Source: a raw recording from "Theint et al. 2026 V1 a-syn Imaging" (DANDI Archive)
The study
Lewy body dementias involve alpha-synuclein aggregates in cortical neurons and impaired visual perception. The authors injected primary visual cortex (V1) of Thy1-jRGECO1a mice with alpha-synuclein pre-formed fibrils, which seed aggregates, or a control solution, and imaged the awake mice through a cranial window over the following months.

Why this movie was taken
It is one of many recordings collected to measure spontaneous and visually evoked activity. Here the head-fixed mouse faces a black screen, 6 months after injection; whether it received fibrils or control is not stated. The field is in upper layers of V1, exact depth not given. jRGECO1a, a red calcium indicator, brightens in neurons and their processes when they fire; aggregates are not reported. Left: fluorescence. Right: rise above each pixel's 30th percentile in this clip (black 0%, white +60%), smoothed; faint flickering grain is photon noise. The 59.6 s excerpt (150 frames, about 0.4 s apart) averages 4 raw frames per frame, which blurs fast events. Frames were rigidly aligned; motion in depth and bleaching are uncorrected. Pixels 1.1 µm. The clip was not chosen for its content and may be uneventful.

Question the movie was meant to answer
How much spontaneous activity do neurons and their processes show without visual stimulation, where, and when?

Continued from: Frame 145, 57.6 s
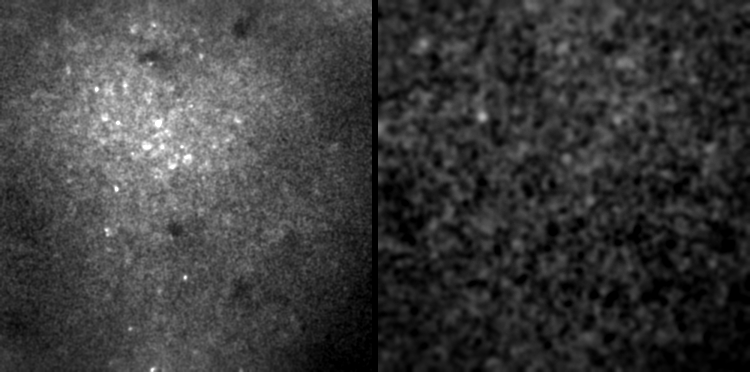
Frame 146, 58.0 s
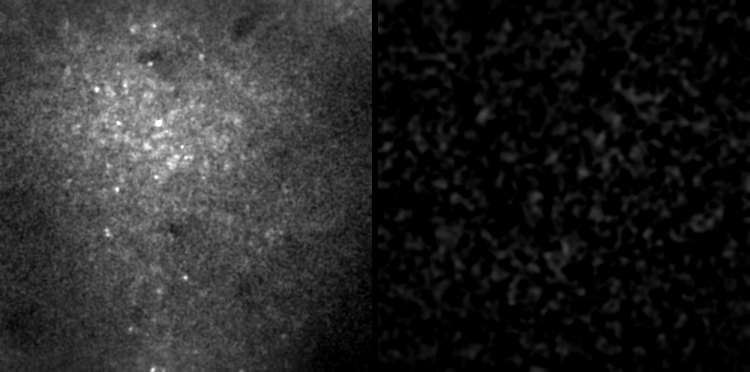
The neuropil loses its gradually built rise within one 0.4 s step: calcium signal drops from about 10% to baseline over the whole field, including the upper part that had been raised most. In these mice jRGECO1a halves in under 0.2 s [PMC6181368], so only a small remnant of 1 to 2% should be left if the shared input stops soon after 57.6 s. The drop is slightly more complete than that, but by no more than the usual frame-to-frame wandering of the baseline. The vessels and steady profiles keep their arrangement, and refocusing is not needed.

The structure raised at 57.6 s, well to the side of the brightest central point, falls more slowly than the neuropil: it keeps about a fifth above its surroundings, roughly half its peak. A tail that outlasts the neuropil favours spiking in this cell over passage through focus.

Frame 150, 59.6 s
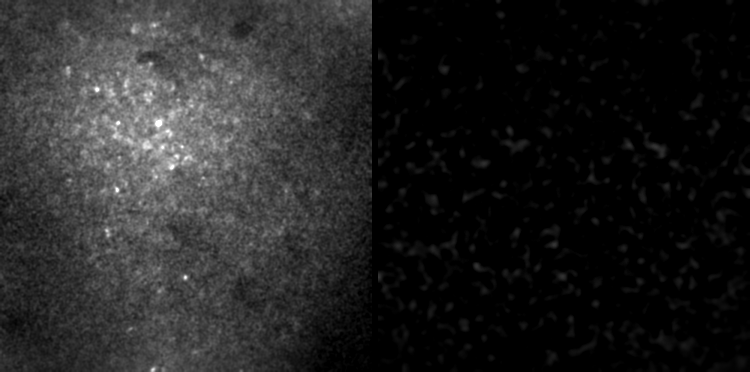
The neuropil of upper-layer V1 ends the clip at one of its lowest calcium levels, with little sign of cells firing. Signal lifts by only about 2% beforehand, slightly more in the lower right at 58.8 s and in the upper left at 59.2 s, then falls to nearly 4% below baseline by 59.6 s. Weak, shifting input that then lapses would fit. One structure in the dim lower right, seen before at 17.2 s, rises by about a third at 59.2 s and is mostly back by 59.6 s: a possible brief event where noise is high.

Across the minute, spontaneous activity is sparse and brief but clearly present. The ring-shaped soma fires repeatedly, most strongly at 29.2 and 30.8 s, and several other small structures return at fixed places. Broad neuropil rises come and go as fast as the indicator allows, and the vessels and steady structures stay in place through them, so shared input explains them better than brain movement. Nothing here indicates whether the animal received fibrils.

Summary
Pyramidal neurons probably supply most of the jRGECO1a signal in this patch of upper-layer V1. Spikes admit calcium, which brightens the indicator quickly; in Thy1-jRGECO1a V1 cells it halves in about 110 to 180 ms [PMC6181368]. The neuropil of mingled dendrites and axons reports their pooled activity.

The tissue was quiet for most of the minute. Broad neuropil rises of about 8 to 14% peaked at 2.8, 29.2, 32.4, 36.8, 39.2 and 57.6 s and mostly fell within 0.4 s, as brief shared input should with this indicator. Weaker rises lasted longer, as at 18.4 to 19.6 s and 51.2 to 52.4 s. Vessels and steady structures kept their pattern through these rises, so movement in depth is an unlikely main cause.

One ring-shaped soma fired repeatedly: at 10.4 to 12.0, 21.2, 28.0 to 29.6, 30.8, 32.4, 34.8, 38.0, 44.8 and 51.6 s, reaching at least 60% at 29.2 s. Other small structures returned at fixed places: near the upper edge at 1.6, 5.6, 9.6, 27.2, 33.6 and 35.2 s; beyond the upper gap at 32.4 and 40.4 s; in the upper field at 26.0, 43.6 and 48.4 s; toward the upper left at 28.4, 29.2, 39.2 and 47.6 s. The clip ended quiet at 59.6 s.

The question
The movie answers the question in part. Without visual stimulation, activity was sparse and brief. It appeared in about a dozen compact structures, most 7 to 12 µm wide and so probably small somata, mainly in the upper and central field, and as neuropil rises shared across the field. The ring-shaped cell is the strongest evidence: at 30.8 s it rose by at least 40% with the neuropil up by less than 2% and its neighbours steady. Some cells fired alone, others with the broad rises.

Spike counts cannot be given: several raw frames were averaged and dim cells lie near the noise. A momentary change in illumination could add to the most uniform rises, but not to those that favoured one region, as at 25.2 and 57.2 s. One clip of unknown treatment says nothing about alpha-synuclein's effect.

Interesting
1. Several compact points, including the brightest central one, persist from 0.0 to 59.6 s without clear transients, although the brightest saturate the display, which would hide small ones. jRGECO1a is known to collect in lysosomes as bright puncta [PMC4846379], so these are good candidates; autofluorescent lipofuscin is another. Their identity is a guess. Spectral imaging and later histology, including lysosomal and phospho-synuclein staining, could identify them.

2. The ring-shaped cell fired both alone (12.0, 28.0, 30.8 s) and with the field (29.2, 32.4 s). It may combine local recurrent input with a shared drive. My confidence in the firing is high, in its cause low. Longer recordings would show how tightly this cell follows the population.

3. The broad rises could follow arousal or movement, but in darkness most layer 2/3 excitatory cells of mouse V1 respond little to running [PMC5030095], so incoming axons or internally generated events are alternatives. Recording locomotion and pupil size, alongside a calcium-insensitive fluorophore to exclude illumination changes, would test this.

